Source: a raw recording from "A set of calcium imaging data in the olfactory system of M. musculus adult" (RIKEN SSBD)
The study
The authors image calcium by two-photon microscopy in living adult mice, in sensory neurons, their glomerular axon terminals and mitral/tufted cells, to compare activity during nasal airflow and during odors at several dilutions.

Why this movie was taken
It is one recording of many. A tracheotomized mouse gets artificial sniffing (one cycle per 0.6 s, inferred) and a 12 s exposure to benzaldehyde 1:100 (inferred from the label). GCaMP3 (brighter when calcium rises) reports mitral/tufted cells, probably dendrites in glomeruli (inferred). Stimulus times are not recorded; onset near 55 s is inferred from sampled trials of the series, so offset would be near 67 s. Both panels show the same 465 x 24 µm strip (0.66 µm per original pixel, enlarged 3x). Top: fluorescence. Bottom: dF/F against 48-53 s, blurred: black no change, red +30%, yellow +80%, white +150% or more, blue -25%, cyan -50%. 259 frames, 0.108 s apart, each the mean of 3 scans, cover 48.0-75.9 s of 81 s. No motion or bleaching correction.

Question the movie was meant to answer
Does mitral/tufted cell calcium change around the odor exposure, and if so where, when and in which direction?

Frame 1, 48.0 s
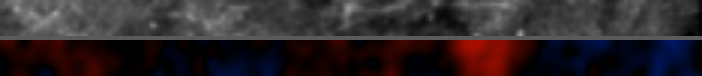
Mitral and tufted cells, the output neurons of the olfactory bulb, are being watched before the inferred odor onset, and they are already active. Each sends an apical dendrite into a single glomerulus, where it branches into a tuft and receives glutamate from sensory axons that all express the same odorant receptor. Periglomerular, short-axon and granule cells shape the output through inhibition. Depolarization and spikes let calcium into the dendrites. GCaMP3 follows a rise within tens of milliseconds but lets go of calcium with a half-time near 0.13 s at body temperature, measured on purified protein (PMC4630588), so a fall can mean that ongoing firing has been suppressed.

The resting fluorescence is a mesh of fine processes with a few brighter strands, consistent with dendritic neuropil, though glomerular borders cannot be drawn from such a narrow strip. One patch about 50 µm wide, plausibly part of one glomerulus, sits roughly 15% above its own baseline average and just over 20% at its core, while tissue at one end is slightly below and the rest is near zero. Calcium therefore fluctuates locally without odor. Artificial sniffs could drive this, since airflow alone excites some sensory neurons in other work, but spontaneous bursting is equally possible from one frame. Benzaldehyde will test which domains are excited or suppressed against this moving background.

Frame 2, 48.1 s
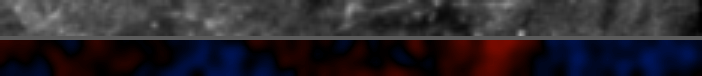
The active patch of mitral/tufted dendrites stays above its baseline but is weaker, at roughly 8% on average instead of 14%, and the flank facing the middle of the strip has lost more than the opposite side. Calcium is probably being cleared after a burst, through pumps and buffering. A loss of nearly half within 0.1 s is about as fast as GCaMP3 can dim at body temperature (PMC4630588), so firing would have to have stopped almost completely; photon noise or slight tissue movement may add to it.

Elsewhere the dendrites shift by only a few percent. The tissue beyond the patch, and another stretch in the first half of the strip, sit slightly below baseline. This is too small and brief to read as inhibition. The 50 µm outline noted earlier is therefore not a reliable glomerular border. Only a return of the signal at the 0.6 s sniff period would favour airflow drive over spontaneous bursting.

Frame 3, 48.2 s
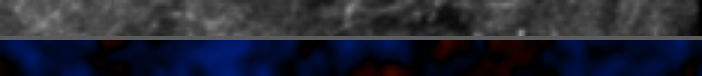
The dendrites in the active patch have lost almost all of their excess signal, going from about 14% to 8% to within a few percent of baseline in 0.2 s. Three frames in the same direction make photon noise alone a weaker explanation than I suggested. Falling calcium, as firing pauses and pumps and buffers clear the ions, can explain the loss, because the half-time is close to GCaMP3's own limit at body temperature.

Much of the remaining neuropil dips at the same time, to roughly 3-7% below its own average, most clearly in the first half of the strip. A dip shared by so many domains could be the trough of a common sniff-driven rhythm, or slight movement of the tissue out of focus, since motion is uncorrected. Inhibition confined to one glomerulus would not explain it. A rebound near 48.6 s, one sniff after the first frame, would favour airflow.

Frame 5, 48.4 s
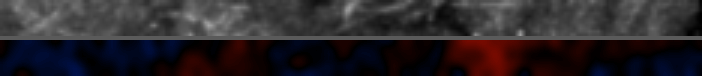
Calcium is rising again in the mitral/tufted dendrites of what appears to be the same 50 µm domain. Its signal stayed near baseline until 48.3 s, then climbed to roughly 10% above it, and 15% at the core, in about 0.1 s. So abrupt a rise fits a synchronized burst, with glutamate from sensory axons or between dendrites of one tuft depolarizing them together and calcium entering through voltage-gated channels and NMDA receptors. A second stretch in the first half of the strip goes from about 6% below its average to slightly above, while the end beyond it stays low.

The fine processes keep their positions, making sideways movement a poor explanation, though a focus shift remains possible. The return at 48.4 s could be the upstroke of a peak near 48.6 s, so it favours sniff drive without proving it. Recurrence in one place also suggests that I dismissed this patch as a functional unit too quickly, perhaps one glomerulus.

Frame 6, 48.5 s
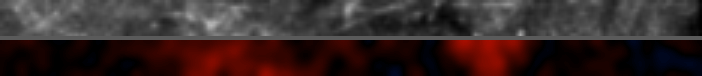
Calcium is now rising in a second group of mitral/tufted dendrites, in the first half of the strip, while the first domain holds at roughly 14% above baseline. The second group, about 70 µm across, climbs from about 2% to roughly 11%, and nearly 20% in places, within 0.1 s, and its brighter strands gain fluorescence without moving. Synaptic drive probably reached both domains within about 0.1 s of each other. The first led by one frame, and different sniff latencies between glomeruli could explain that, but a single frame is weak evidence.

The end of the strip beyond the second group also recovers from a few percent below its average to near zero, so part of the rise is shared. A common airflow input fits, but so does tissue returning to focus; a focus shift alone would less easily explain two such distinct domains. Sniff drive gains some support, and repetition over further cycles would be needed to confirm it.

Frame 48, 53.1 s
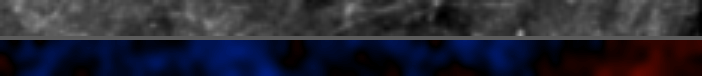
Airflow alone is probably pacing the mitral/tufted dendrites, because calcium has risen and fallen once per artificial sniff, every 0.6 s, throughout the past 4.5 s. The rhythm is small, about 3-5% above and below the mean in each domain. The first domain's bursts shrank from about 13% at 48.5 s to 6% or less, and the second group's from 11% to a few percent, so burst size varies between sniffs, perhaps through adaptation or inhibition. In the latest cycle the second group ends about 7% below its average. The baseline average includes the earlier bursts, and slight bleaching may add to the deficit, so this is not evidence of odor suppression. In other work sensory neurons and bulb output neurons also lock to sniffing without odor, at least partly through mechanosensation (PMC7378796).

Much of the first two-thirds of the strip is low at 52.5 s, recovers by 52.8 s and is low again at 53.1 s. The tissue beyond the first domain peaks earlier, by nearly 0.2 s or a third of a cycle, so it is already rising again, about 5% above its average, while the rest is low. Different sniff phases among glomeruli could explain this, and it corrects my emphasis on one shared dip; a uniform focus shift fits less well, though tilting tissue could mimic it.

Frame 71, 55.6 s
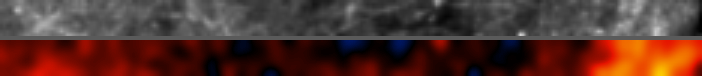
Benzaldehyde has probably begun to drive mitral and tufted cells, about 0.6 s after the inferred onset. In dendrites beyond the first domain, calcium dipped just below baseline by 55.3 s, reached about 6% above it at 55.5 s, then jumped to nearly 50% within 0.1 s, with about 70% at the core. One sniff earlier, at 55.0 s, this tissue peaked only about 7% above baseline, so the ordinary airflow rhythm does not account for the jump. Its strands brighten in place across about 70 µm, up to the edge of the strip, which fits a synchronized burst driven by sensory axons whose receptor binds the odor.

The opposite end, which until now showed only its few-percent sniff rhythm, rises to about 15%, and 25-30% in its strongest strands, perhaps because its receptor is less sensitive or its input arrives later. The dendrites between stay near baseline, including most of the two domains active before odor, which argues against a uniform focus shift. Activation on following sniffs would distinguish an odor response from a chance burst; no suppression is evident yet.

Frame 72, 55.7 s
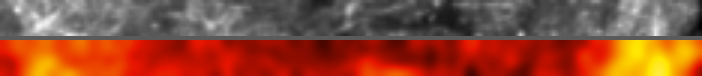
Mitral and tufted dendrites are now being recruited along almost the whole strip, with the strongest calcium rise still in the tissue beyond the first domain. There it climbs from nearly 50% to about 70% above baseline, so calcium entry or GCaMP3's delayed response to it continues. The opposite end roughly triples its signal, from about 15% to 45%, as its strands brighten in place. It reaches half of its first burst about 0.1 s after the far end, so delayed sensory input is more plausible than I could say before, though weaker drive remains possible.

Dendrites in between go from near baseline to roughly 20-25%, with one mid-strip patch at 35-45%. Benzaldehyde at 1:100 could be reaching lower-affinity receptors, or the ordinary sniff upstroke could be adding to the odor drive. The spared middle I used against a focus shift lasted only one frame; scattered light or slight refocusing may contribute to the shared rise, but would less easily explain the much stronger ends. No domain is visibly suppressed.

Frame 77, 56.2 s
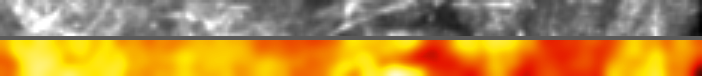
Benzaldehyde is now probably driving mitral/tufted dendrites sniff by sniff. In the tissue beyond the first domain, calcium peaks near 55.8 s at about 75%, sags to about 48% by 56.1 s, then rebounds to nearly 70%. The opposite end peaks at almost the same time at 67%, dips to 55%, and reaches about 85%, above 100% in its strongest strands. This second rise comes about 0.6 s after the first, making a chance burst unlikely. Neither end returns to baseline between bursts, so calcium and slowly decaying GCaMP3 signal probably sum across sniffs.

Dendrites around the second group peak later, near 55.9-56.0 s, consistent with differing sensory latencies or local inhibition. The first domain, near 40% on the first sniff, now jumps to about 65%, so it is strongly excited too. A mid-strip patch barely dips, its core staying near 100% and ending near 130%; slower clearance or more sustained input could explain this. A neighbour of the far end falls to about 20% before recovering to nearly 40%: weak excitation, not suppression. Since the opposite end now exceeds the far end, my suggestion of a less sensitive receptor there loses support.

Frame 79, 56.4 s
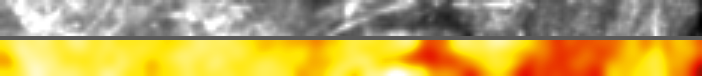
Benzaldehyde is probably still driving the second sniff's burst, and mitral/tufted dendrites in the first half of the strip are now catching up. Around the second group, calcium climbs from roughly 70% to 95% above baseline in 0.2 s, with most of the gain by 56.3 s, and the bright strands intensify in place. The first domain, barely touched at the start of the first sniff, has reached about 80%, and the bright mid-strip strand more than 90%. The far end topped out near 77% at 56.3 s and has begun to fall. The second group also peaked later on the previous sniff, so a difference in sensory latency or local inhibition remains plausible, though its new peak has yet to show.

The opposite end reaches about 105%, above its previous peak, so calcium and slow GCaMP3 signal are probably summing across sniffs. The mid-strip patch nears 150% at its core; low resting fluorescence there may inflate the percentage, a possibility I omitted earlier. The dim gap beside it and the far end's neighbour stay at only about 45%, so excitation remains uneven, and no domain is suppressed.

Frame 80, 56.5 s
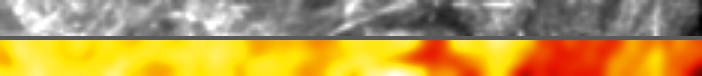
Mitral/tufted dendrites in nearly every domain have passed the peak of their second odor-driven burst. At the opposite end, calcium falls from about 106% to 90% above baseline, and its bright strands dim in place. The far end slips from roughly 71% to 58%, and the second group from 96% to 86%. Firing has probably paused between sniffs, letting pumps and buffers clear calcium while GCaMP3 decay keeps the signal high. Both ends last peaked near 55.8 s, so a turnover about 0.6 s later strengthens the case for sniff locking.

The second group turns over in the same frame as the opposite end, so the lag seen on the first sniff is now at most about one frame, and later input or delaying inhibition is less needed to explain it. The far end, which was already falling a frame earlier, still leads. The core of the mid-strip patch remains near 140%, and the first domain near 75%, while the far end's weakly excited neighbour falls to about 36%. This unevenness makes a uniform focus shift less likely. The fall is decay from excitation, with no domain below baseline.

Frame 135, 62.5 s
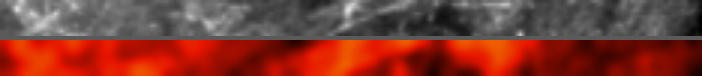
Mitral and tufted dendrites are still being excited sniff by sniff, but the response has shrunk strongly while benzaldehyde is probably still present. It was largest on the second and third sniffs, with the opposite end peaking at about 109% near 57.0 s, and then each burst was generally smaller than the last. By now the opposite end swings between about 16% and 42%, the far end between 7% and 31%, and the second group peaks near 26%. The mid-strip patch lost most of its signal. The bright mid-strip strand, peaking near 50%, and dendrites past the dim gap, near 41%, are now among the strongest.

Sensory neuron adaptation, GABAergic inhibition of their terminals, or stronger local inhibition could explain this; an earlier odor offset or bleaching cannot be excluded. Other studies disagree on the site: with repeated odor the bulb's output declined more than its input (PMC8474650), while habituation after a 30 s odor was traced to reduced peripheral input (PMC4585128). Bursts no longer build on one another, yet most domains stay above baseline between sniffs, the strand by nearly 30%. The second group now peaks within a frame of the opposite end, so the first-sniff latency difference was not stable. Each burst halves in about 0.2 s, which GCaMP3 can follow at body temperature. No domain is suppressed.

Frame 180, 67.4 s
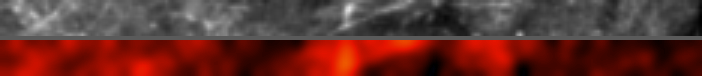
Mitral and tufted dendrites are still bursting once per sniff close to the inferred odor offset, and the reduced response has declined only slowly in 5 s. The latest burst is the twentieth since onset, which at 0.6 s per sniff spans 12 s. In this cycle, calcium is lowest at 66.8-66.9 s, peaks at 67.1 s and is mostly gone by 67.4 s. The opposite end peaks at about 36%, the far end at 22% and the second group at 17%, each somewhat lower than at 62.3 s. Most of the early loss was therefore complete by 62.5 s, as expected if adaptation or inhibition had nearly reached a plateau.

The bright mid-strip strand still reaches about 50% and stays near 26% in its trough, so its dendrite probably receives more sustained input or adapts less. Dendrites past the dim gap also nearly hold their response, peaking at 37%. This unevenness makes bleaching a poor main explanation for the shrinkage. The far end's fall to below 10% within 0.2 s is within what GCaMP3 decay allows. One cycle cannot reveal an offset effect, and no domain is persistently suppressed.

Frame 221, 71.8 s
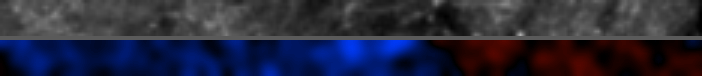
Mitral and tufted dendrites have lost their odor-driven excitation, and many now sit below their pre-odor average, about 4-5 s after benzaldehyde probably ended. The end was uneven. The opposite end, bright strand and dendrites past the dim gap gave no further burst after 67.1 s and were near baseline by 67.8 s, while the far end burst once more, to about 21%, at 67.7 s and the second group to 12%. Traces of odor still clearing from the nose, or airflow alone, could have driven that last burst. Since about 69 s the opposite end has stayed 5-12% below its average, and the bright strand, among the most excited dendrites before, about 17% below. The deficit lasts several sniff cycles, so it is not just a trough.

It could be suppression: lingering inhibition, afterhyperpolarization, or sensory neurons still adapted and answering airflow weakly. Loss of excitatory drive is plausible, since suppression in these cells mostly came with reduced glutamate input in other work (PMC8059884). Dendrites past the dim gap fell about 11% below average at 69.2 s but have returned to about 5% above; the far end stays within a few percent. Uniform bleaching cannot produce this split, but focus drift, especially across a thin strand, or uneven bleaching could. Only a weak rhythm remains, with small rises every 0.6 s, consistent with airflow drive alone. Recovery toward baseline would favour suppression over drift.

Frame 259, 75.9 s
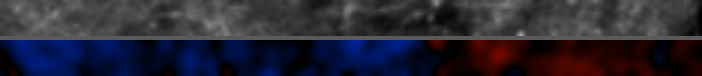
Mitral and tufted dendrites have largely returned to a sniff-linked rhythm, about 8-9 s after benzaldehyde probably ended. In the latest cycle, dendrites past the dim gap burst most strongly: calcium rises from near the pre-odor average at 75.2 s to about 16% above it, and nearly 30% at the core, by 75.5 s, then falls to about 4% by 75.8 s. The far end peaks at about 10% one frame earlier, as it also led before odor, perhaps because its sensory input arrives sooner.

In the first half, including the opposite end, calcium climbs from about 5-9% below to near average at 75.5 s, then sinks again, much like the pre-odor swings. The bright strand's deficit, steady near 17% until about 73 s, shrank to about 5% averaged over the latest cycle, and the strand touched its pre-odor level at 75.5 s. This recovery favors transient suppression or fading sensory adaptation over permanent bleaching, but returning focus remains possible. The split between the two sides has narrowed to a few percent between bursts and could reflect tilt or drift, so the earlier post-odor deficit is not secure evidence of inhibition from this trial alone.

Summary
Mitral and tufted dendrites receive glutamate from sensory axons in glomeruli, and local inhibition shapes their output; GCaMP3 reports the resulting calcium. Before odor (48.0-55.4 s), every domain but the dim gap showed a clear rhythm at the 0.6 s sniff period, usually within 5% of its mean with occasional bursts of 10-15%, consistent with airflow drive. The far end led the opposite end by nearly 0.2 s. From 55.5-55.6 s, calcium jumped at the far end, then along nearly the whole strip by 55.7 s. Over the first two or three sniffs bursts summed, and several domains neared or exceeded 100% at 56.3-57.0 s. Bursts then shrank over about 5 s toward a slowly declining, sniff-modulated plateau. Sensory adaptation or growing inhibition could explain this. Twenty odor-driven bursts, 12 s in all, ended at 67.1 s, with one more small burst at the far end and second group at 67.7 s. Excitation was largely gone by 68 s. The opposite end then sat about 9% and the bright strand about 17% below baseline until about 73 s, and both partly recovered by 75.9 s.

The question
Yes: calcium rises around the inferred exposure, so the movie answers clearly for excitation. All domains increase. The far end leads the first sniff, but by 56.4 s the opposite end, second group, strand and mid-strip patch average 93-108%, the dendrites past the dim gap about 80% and the far end about 75%; the dim gap and the far end's neighbour respond least. The response lasts about 12 s, matching the inferred exposure, though stimulus times were not recorded. No domain is suppressed during odor. A decrease follows odor, and three other benzaldehyde trials labelled as the same field show it in the same places and at the same time, which makes chance focus drift unlikely; movement repeated with each trial is not excluded. Without a blank trial, odor specificity cannot be shown, and neither cell type nor glomerular borders are identified.

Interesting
1. Domains decline to different degrees. Averaged over the late odor period, the bright strand keeps about 40% of its early peak, the two ends and the dendrites past the dim gap 20-27%, and the second group and mid-strip patch about 15%. The strand kept 41-45% in the other trials too, so the difference is fairly secure; the mechanism is not. Published work places adaptation both in the bulb (PMC8474650) and in sensory neurons (PMC4585128). Image sensory terminals and mitral/tufted dendrites together, then block GABA receptors locally.

2. After odor, the bright strand fell 10-19% and the opposite end 9-12% below baseline in all four trials. This could be lingering inhibition, afterhyperpolarization or weaker airflow input to adapted sensory neurons. Confidence is moderate that the dip follows the stimulus, low for its cause. Repeat with blank trials, a calcium-insensitive red marker to detect drift, and airflow paused after odor.

3. The far end leads the opposite end by nearly 0.2 s before odor and by 0.06-0.08 s during it, and this repeated in the other trials. The second group's lag of about 0.1 s behind the opposite end was limited to the first sniff. Odor may compress airflow latencies between glomeruli; the lead is fairly secure, its cause unknown. Faster line scans, varying concentration and sniff rate, would test it.

